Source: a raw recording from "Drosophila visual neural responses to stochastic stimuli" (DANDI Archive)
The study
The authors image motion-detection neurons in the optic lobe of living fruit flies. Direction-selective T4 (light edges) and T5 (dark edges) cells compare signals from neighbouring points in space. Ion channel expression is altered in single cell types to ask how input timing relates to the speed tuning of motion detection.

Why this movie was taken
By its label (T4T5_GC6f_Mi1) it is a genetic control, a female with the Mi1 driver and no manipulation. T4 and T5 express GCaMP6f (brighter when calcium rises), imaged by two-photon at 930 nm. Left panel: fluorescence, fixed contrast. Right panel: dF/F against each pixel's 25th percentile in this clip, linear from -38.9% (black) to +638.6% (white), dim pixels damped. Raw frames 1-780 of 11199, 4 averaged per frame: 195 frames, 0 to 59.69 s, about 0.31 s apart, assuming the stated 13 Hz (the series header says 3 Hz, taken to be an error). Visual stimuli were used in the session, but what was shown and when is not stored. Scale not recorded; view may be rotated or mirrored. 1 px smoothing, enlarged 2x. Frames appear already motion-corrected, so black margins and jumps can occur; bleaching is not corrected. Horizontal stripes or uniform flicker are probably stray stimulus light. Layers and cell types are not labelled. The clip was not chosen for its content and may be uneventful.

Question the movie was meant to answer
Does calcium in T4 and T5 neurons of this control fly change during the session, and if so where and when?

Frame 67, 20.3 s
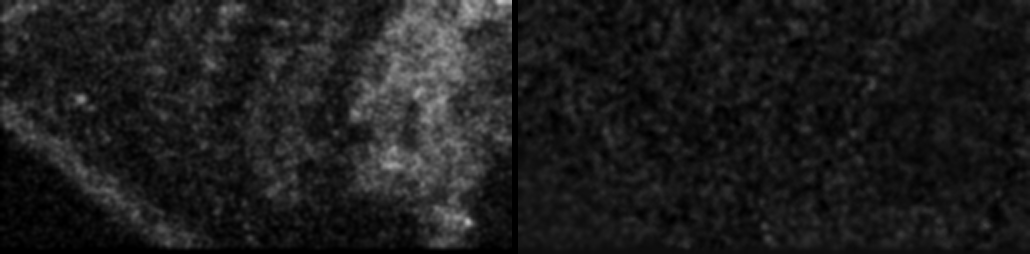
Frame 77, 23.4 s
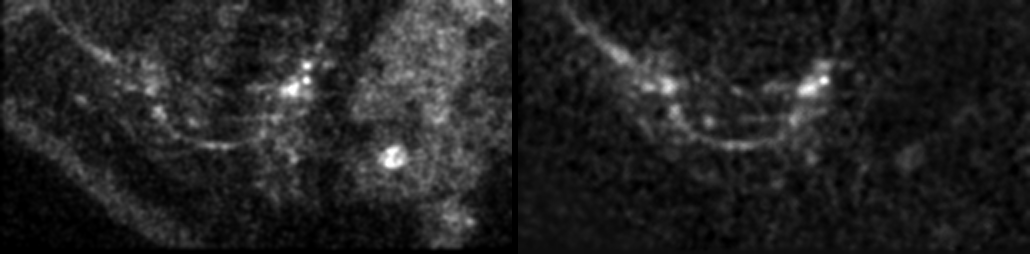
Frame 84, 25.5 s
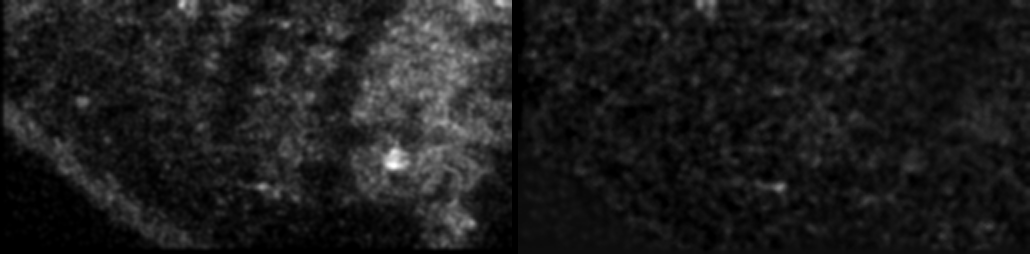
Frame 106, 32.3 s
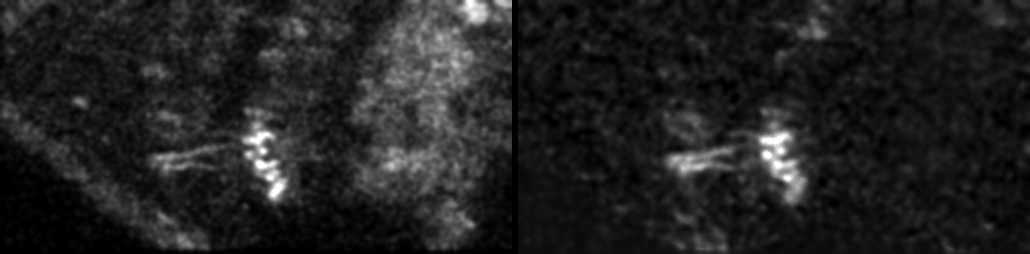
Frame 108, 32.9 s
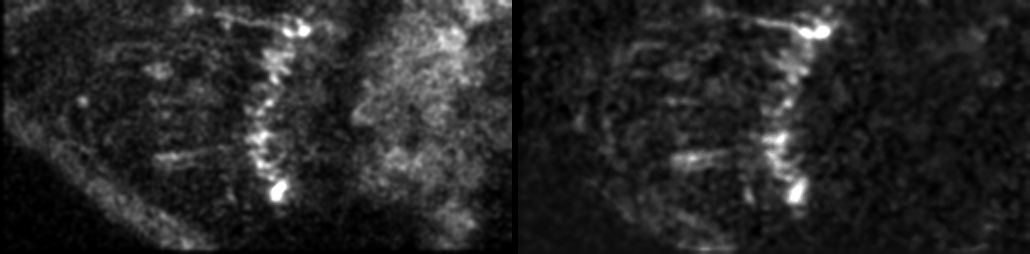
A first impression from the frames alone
One probable T4/T5 cell body responds to only one of the five responses and clears about seven times more slowly than the terminals. Seen: this site rises to about 70% dF/F at 22.2-23.7 s and decays until about 30 s. It shows no comparable rise in responses 1, 3 or 5, which use the strip route. It also shows none in response 4, which uses the same outside fibre route but runs the other way along the bands. Known: each T4/T5 cell prefers one direction and one edge polarity. Inference: the site may be a soma reporting its own cell's tuning, so a slow somatic signal could be used to tie a cell body to one layer and one direction. The site also looks brighter in the raw panel at 0-3.4 s than at 9-20 s. That could be the tail of an earlier matching response before the clip, though dF/F there is too close to noise to be sure.

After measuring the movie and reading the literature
One probable cell body answers one dark edge
In one living fly, one round spot that is probably a motion-sensing cell body lit up in only one of five visual responses and faded over several seconds, more slowly than nearby nerve endings and than eight other spots in the same layer, for a reason that could not be tested.

What could not be tested comes first: one event with a visible onset, in one site of one fly, without the stimulus log, a cell label, the rest of the session or the source paper.

In the field that looks like the T4/T5 cell-body layer, one disc of 6 px radius brightens by 87% at 23.4 s and is still about 20% up at 30 s. Movement and stray light do not explain it. The movie is one plane, not a projection. Averaging four raw frames blurs time by 0.31 s, which cannot make a 5 s decay, though it can lengthen the fastest terminal decays; one-pixel smoothing cannot make a 6 px disc but hides any nuclear hollow. The excerpt matters more: it holds only five responses, so 'one of five' could change over the session.

The site joins one of the five responses: fitted amplitude 0.89 in the second, none positive elsewhere, with small maxima of 0.09-0.16. It starts the clip raised by 26% and falls with a time constant of about 10.6 s, not 5 s. An earlier event is the likely reason, but it is not seen.

Light leaking into the empty corners records the screen. It rises in responses 1, 3 and 5 and falls in 2 and 4. By known biology a darkening-only site suggests T5. Activity sweeps opposite ways in 2 and 4. The second sweep crossed every height of the band, but only 39% of the pixels active when the site rose responded again, so receptive-field position remains a rival to direction preference.

The decay claim is narrowed. The site's time constant is 4.6-5.2 s against a median of 0.62 s in 16 terminal spots, but 1.45 s for the whole band. None of eight other cortex sites, chosen for large changes, is as slow: 0.8-2.7 s. So slowness belongs to this site, not to T4/T5 somata as a group. The cause is untested. Indicator load looked attractive because the site is the brightest, but brightness does not predict decay across the nine sites.

In other flies, the slow single-response profile appears in 0 of 5 movies; compact contrast-preferring sites appear in 2 of 5, with three uninformative.

The nearest opened paper reports slow, stimulus-specific calcium in Kenyon cell bodies. What is left is one probable T5 soma with an edge preference, an expected extension. Faster neighbouring sites would serve better for assigning cell bodies to subtypes.

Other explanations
1. Slow clearance in all T4/T5 somata. Against: 0 of 8 other fitted sites is as slow as A (0.8-2.7 s). For a milder general slowing: most are still slower than the 0.62 s terminal median, but several may mix neuropil or several cells. Full effect about 0.15.
2. Receptive-field position instead of direction. Partly tested: every height of the band active in response 2 is also active in response 4 (0.64-0.94 dF/F), so the second sweep did cross that region. But only 39% of the band pixels active when A rose also responded in response 4, and A's own field is unknown. About 0.3.
3. Another cell type or glia. For: A is an outlier in brightness and decay. Against: single-response tuning and onset with the terminals. About 0.1.
4. Neurite bundle in cross-section. Against: filled 6 px disc. About 0.07.
5. Motion, focus or stray light. Against: sub-pixel shifts, local change of about 450 units versus about 20 units of stray light that falls as A rises. Below 0.02.
6. Several seconds of firing rather than slow clearance. Not excluded; the cell's terminal is unidentified.

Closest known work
NEAREST, PMC5960692 (opened): Kenyon cell somata with GCaMP6f in Drosophila hold stimulus-specific calcium for seconds after odour offset, more than dendrites. Same: slow, stimulus-specific somatic calcium. Differs: olfactory cells and population data. Left as new: one probable T5 soma with an edge preference, n=1, unreplicated.
PMC7188892 (opened): single Kenyon somata used to separate odours. Same: soma as tuning readout; differs in cell class.
PMC8769539 (opened): T4/T5 tuning recorded from axon terminals; in the passages found, cell bodies serve as a depth reference.
PMC5582866 (opened for soma terms, no match; abstract): ON/OFF and four-direction rule used here.
PMC9699699 (opened): nucleus-filled GCaMP neurons respond less, mouse cortex; bears only on a rival.

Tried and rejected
Matching A to one terminal by 5 s filtered correlation: matches spread over the whole response-2 pathway. Nuclear exclusion by radial profile: no site shows a clear hollow at this blur. Free-baseline fits: unstable. Brightness as the predictor of slow decay: no correlation in nine sites. General soma slowness of A's size: 0 of 8 other sites. First script failed on a missing module.

